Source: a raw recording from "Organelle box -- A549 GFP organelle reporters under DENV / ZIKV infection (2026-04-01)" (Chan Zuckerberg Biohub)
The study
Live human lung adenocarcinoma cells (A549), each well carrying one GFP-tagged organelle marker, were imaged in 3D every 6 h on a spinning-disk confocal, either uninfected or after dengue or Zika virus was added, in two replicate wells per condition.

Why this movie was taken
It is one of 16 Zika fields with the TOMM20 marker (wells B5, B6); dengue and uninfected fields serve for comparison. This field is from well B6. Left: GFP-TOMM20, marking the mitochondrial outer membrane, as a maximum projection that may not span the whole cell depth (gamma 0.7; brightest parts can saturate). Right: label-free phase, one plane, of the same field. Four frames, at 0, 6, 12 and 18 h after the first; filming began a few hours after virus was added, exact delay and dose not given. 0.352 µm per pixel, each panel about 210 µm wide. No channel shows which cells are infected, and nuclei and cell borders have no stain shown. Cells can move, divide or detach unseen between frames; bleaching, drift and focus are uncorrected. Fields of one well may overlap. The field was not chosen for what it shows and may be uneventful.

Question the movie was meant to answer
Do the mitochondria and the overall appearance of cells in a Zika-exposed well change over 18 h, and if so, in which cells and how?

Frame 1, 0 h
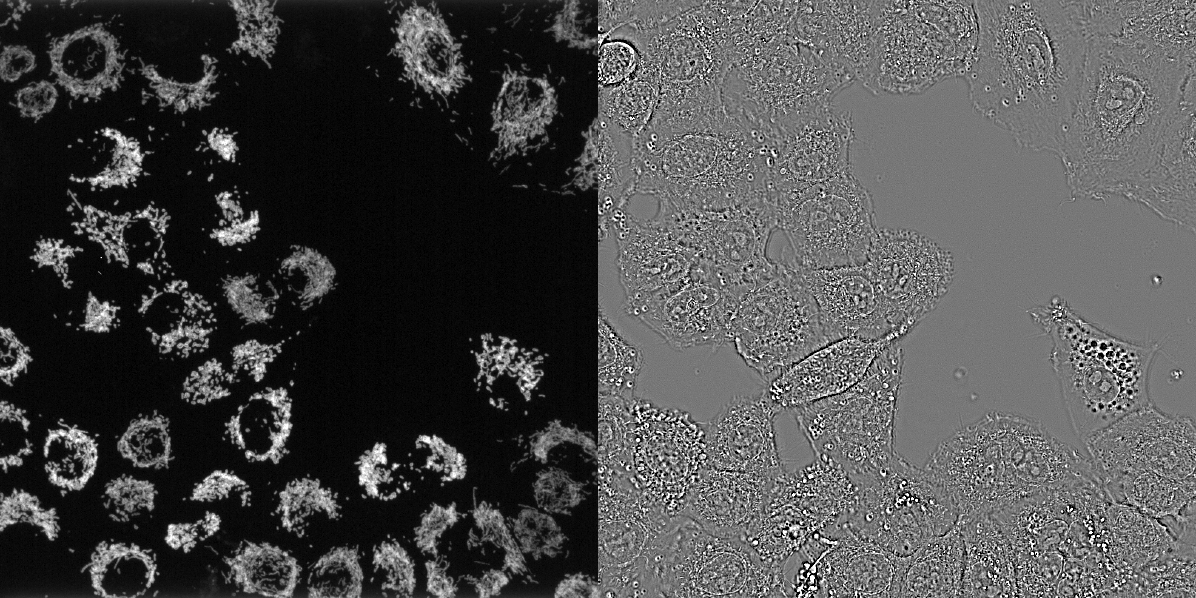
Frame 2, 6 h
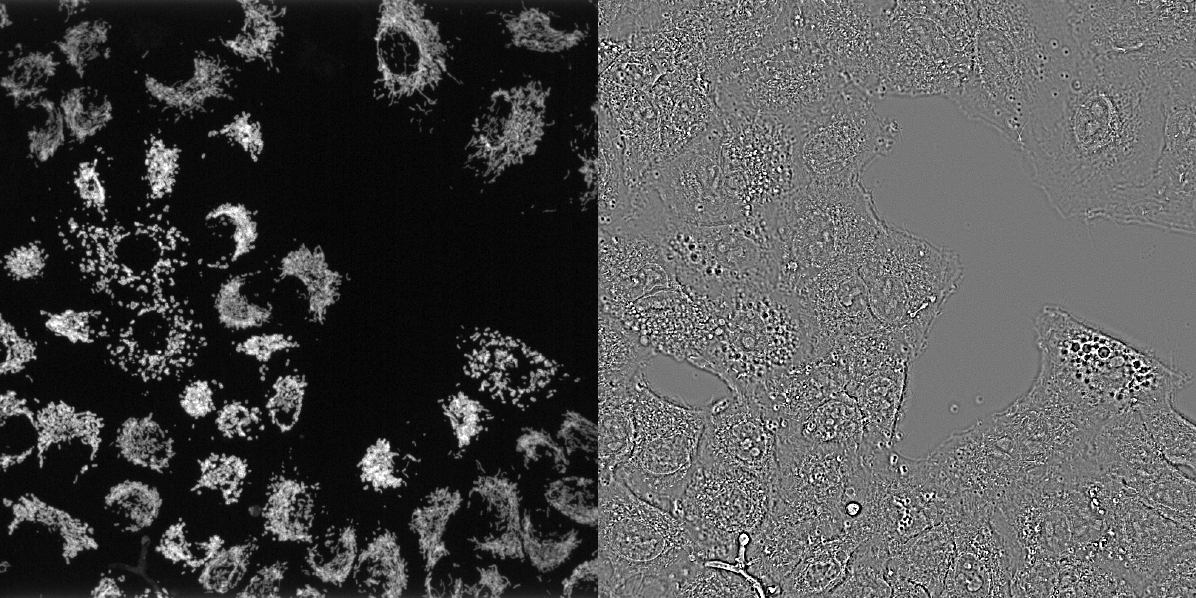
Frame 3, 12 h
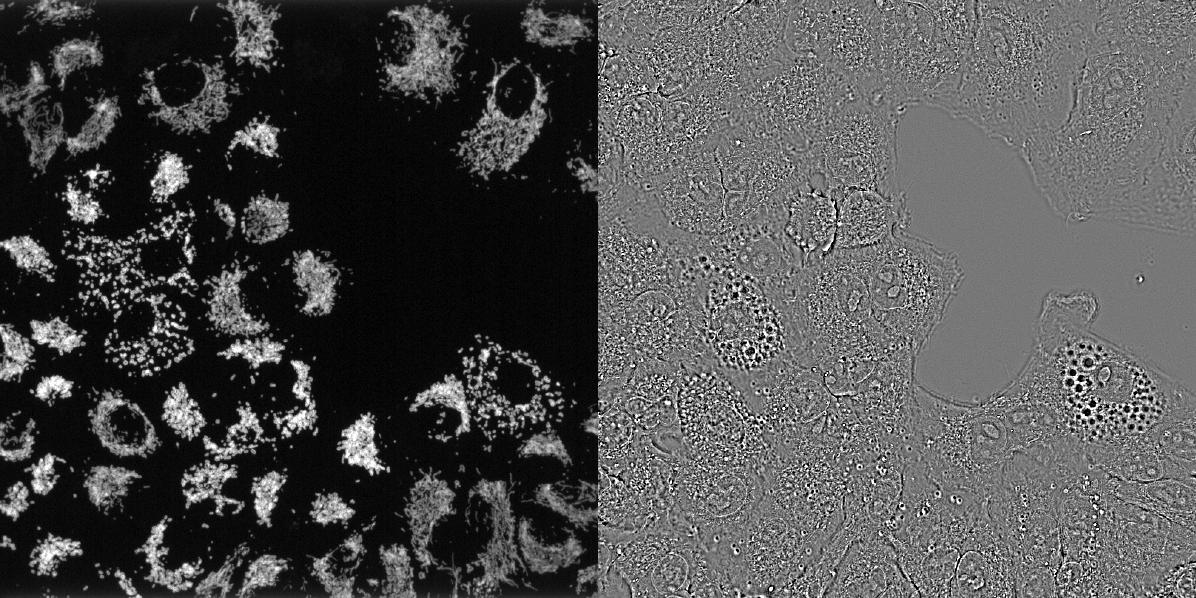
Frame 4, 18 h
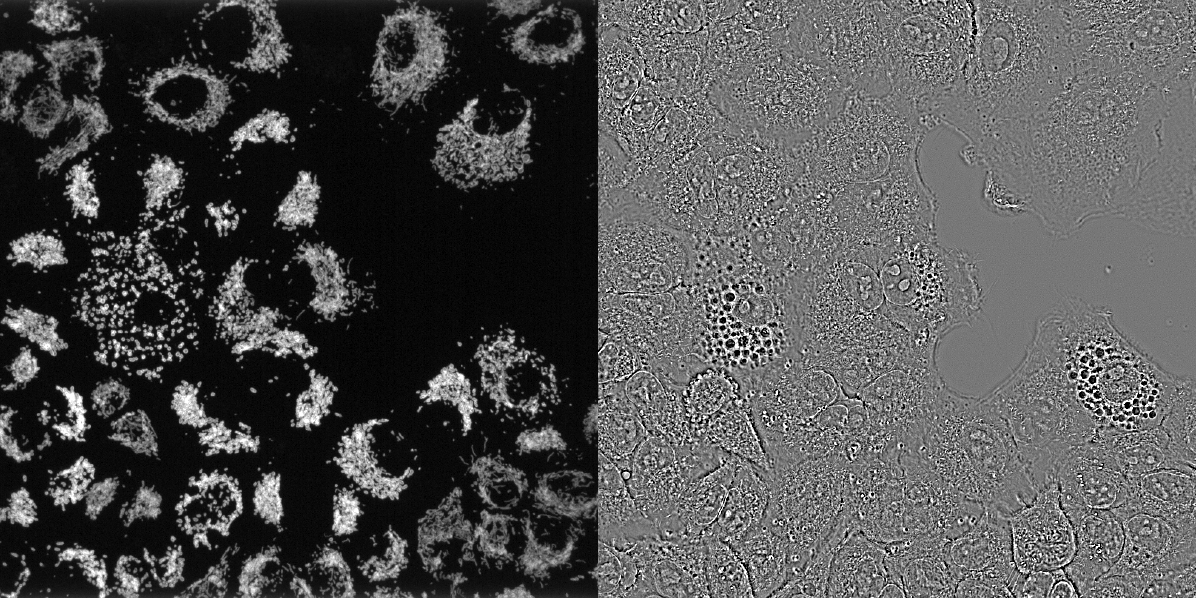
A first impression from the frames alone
Vacuolation and mitochondrial scattering come apart between cells. Seen: the upper left-island cell is strongly fragmented with few inclusions. The cell opposite the gap-edge cell has distinct inclusions by 18 h yet keeps clustered rods and threads. The lower left-island cell already has loosened mitochondria at 0 h, before large inclusions are evident. The gap-edge cell is full of inclusions at 0 h with coarse, clumped mitochondria that scatter only later. Inference: neither change looks like a necessary first step for the other. They may be parallel outputs of one upstream stress, such as ER or endolysosomal disturbance, or independent events.

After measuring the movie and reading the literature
Vacuoles and scattered mitochondria coincide in three cells
In a Zika-exposed well, the three cells that filled with vacuoles also had mitochondria that broke up and scattered, but milder forms of each change can occur without the other, and four cells filmed every 6 hours cannot show which comes first.

What cannot be tested comes first: four frames 6 h apart, with no infection, ER or lysosome signal, cannot show cause or a fixed order. The claims below concern four cells in one field.

The reader proposed that vacuolation and mitochondrial scattering come apart, so neither is a required first step. I scored both in each named cell against 2,080 windows from five other fields.

Three of the four cells fill with round inclusions, dark where nucleoli are bright, suggesting fluid vacuoles (inference). All three reach the 99th percentile of fragmentation at 6-12 h. That co-occurrence is the main pattern seen here. It is also the whole of it: field-wide correlation is 0.57 and 0.55 at 6 and 12 h, but 0.06 and 0.04 once those cells are removed.

The stated dissociations are smaller than written. The upper left cell does have vacuoles, obvious at 6 h. The lower left cell leans mitochondria-first at 0 h in all four settings, as the reader said, but at the 88th-95th percentile, with small inclusions visible by eye; by 6 h both are extreme. The gap-edge cell is a fair case: full of vacuoles at 0 h with ordinary fragmentation, then scattered, then tight again at 18 h. The opposite cell has three to six small inclusions at 18 h with ordinary mitochondria, which may be an early stage. So two of four cells run vacuoles first, one leans the other way and one is undecided.

Other fields support the reader more. Of the 21 most fragmented windows, 15 contain no detected inclusions; of the 21 with most inclusion area, none is highly fragmented. Mild forms can therefore occur apart, though windows are not verified cells. Vacuole load also fails to predict scatter within the three cells. I conclude that the two are separable when mild and coincide in heavily vacuolated cells.

In the left pair TOMM20 is low inside vacuoles, so displacement is possible; in the other two cells that test was inconclusive. One phase plane, projected GFP and flat cells could produce the small differences at 0 and 18 h, and less plausibly the strong changes.

Infection is untested. One of three Zika fields has such cells, one cell is affected at 0 h, and small inclusion clusters occur in an uninfected field.

No paper comes with the archive. The nearest opened papers report Zika-induced fragmentation, Zika vacuolation and order in drug-induced paraptosis; the main Zika vacuolation paper could not be opened. What is left as new is a paired live description of four cells. SEC61B and EEA1 wells of the same experiment could help identify the vacuoles.

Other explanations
1. Vacuoles lead and push mitochondria apart: about 20%. For: gap-edge order; in the left pair TOMM20 inside vacuoles is 0.06-0.10 against 0.17-0.21 with the mask shifted (6-18 h). Against: the test is inconclusive in the gap-edge cell (shifts at or below observed in 41/22/4/33% of trials) and opposite cell (9%); the lower cell leans the other way at 0 h; the upper cell scatters with few vacuoles; gap-edge mitochondria tighten while vacuoles persist.

2. Fully independent events coinciding by chance: about 10%. For: no coupling outside the three cells. Against: three of three at the extreme.

3. Artefact of one phase plane, GFP projection, or flat spread cells in which fragments resolve better: about 15% for the whole co-occurrence. It is a likelier reason for the small dissociations at 0 and 18 h.

Separate question of origin: infection-unrelated stress or senescence is open. For: 1 of 3 Zika fields has such cells, one is full at 0 h, clusters occur in an uninfected field. Against: progression over 18 h in two neighbours, nothing of this size in two uninfected fields.

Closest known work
Nearest opened: PMC7785723 (passages): Zika fragments mitochondria in neural stem and SNB-19 cells, correlating with viral protein and before or independent of caspases. Same: fragmentation varying between cells. Differs: no match for vacuoles in the search; fixed, stained cells.

PMC6385239 (opened at passages): live imaging of gambogic-acid paraptosis; mitochondrial swelling precedes fusion of ER vacuoles. Same question of order; drug, not virus.

PMC7508361 (opened at passages): Zika-infected myoblasts with strong vacuolation by EM. PMC9555206 (opened at passages): Zika vacuoles in neural progenitors. Neither orders the two in the passages read.

PMC7381349 (opened at passages): Zika fragmentation in retinal epithelial cells; notes conflicting reports of elongation and dengue effects in A549.

PMC5470047 (Monel 2017; could not be opened; known from citing text): Zika causes massive vacuolation and paraptosis-like death. It may contain mitochondrial data I could not check.

PMC5342458 (abstract only): vacuolation after viruses and compounds.

Left as new: only paired live description in four unverified A549 cells.

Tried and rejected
Field-level mitochondrial shape did not separate Zika from controls. Vacuoles as swollen mitochondria: against it in the left pair, undecided in the gap-edge and opposite cells. Field-wide coupling: rejected, since it disappears without the three cells. My first reading, that scattering never comes first, was narrowed: in the lower cell at 0 h the mitochondrial rank exceeds the vacuole rank in all four settings. Threshold choice changes the 0 h order in the upper cell and the 6 h rise in the gap-edge cell. Only 3 of 16 Zika fields, 1 of 17 dengue and 2 of 6 uninfected were examined.

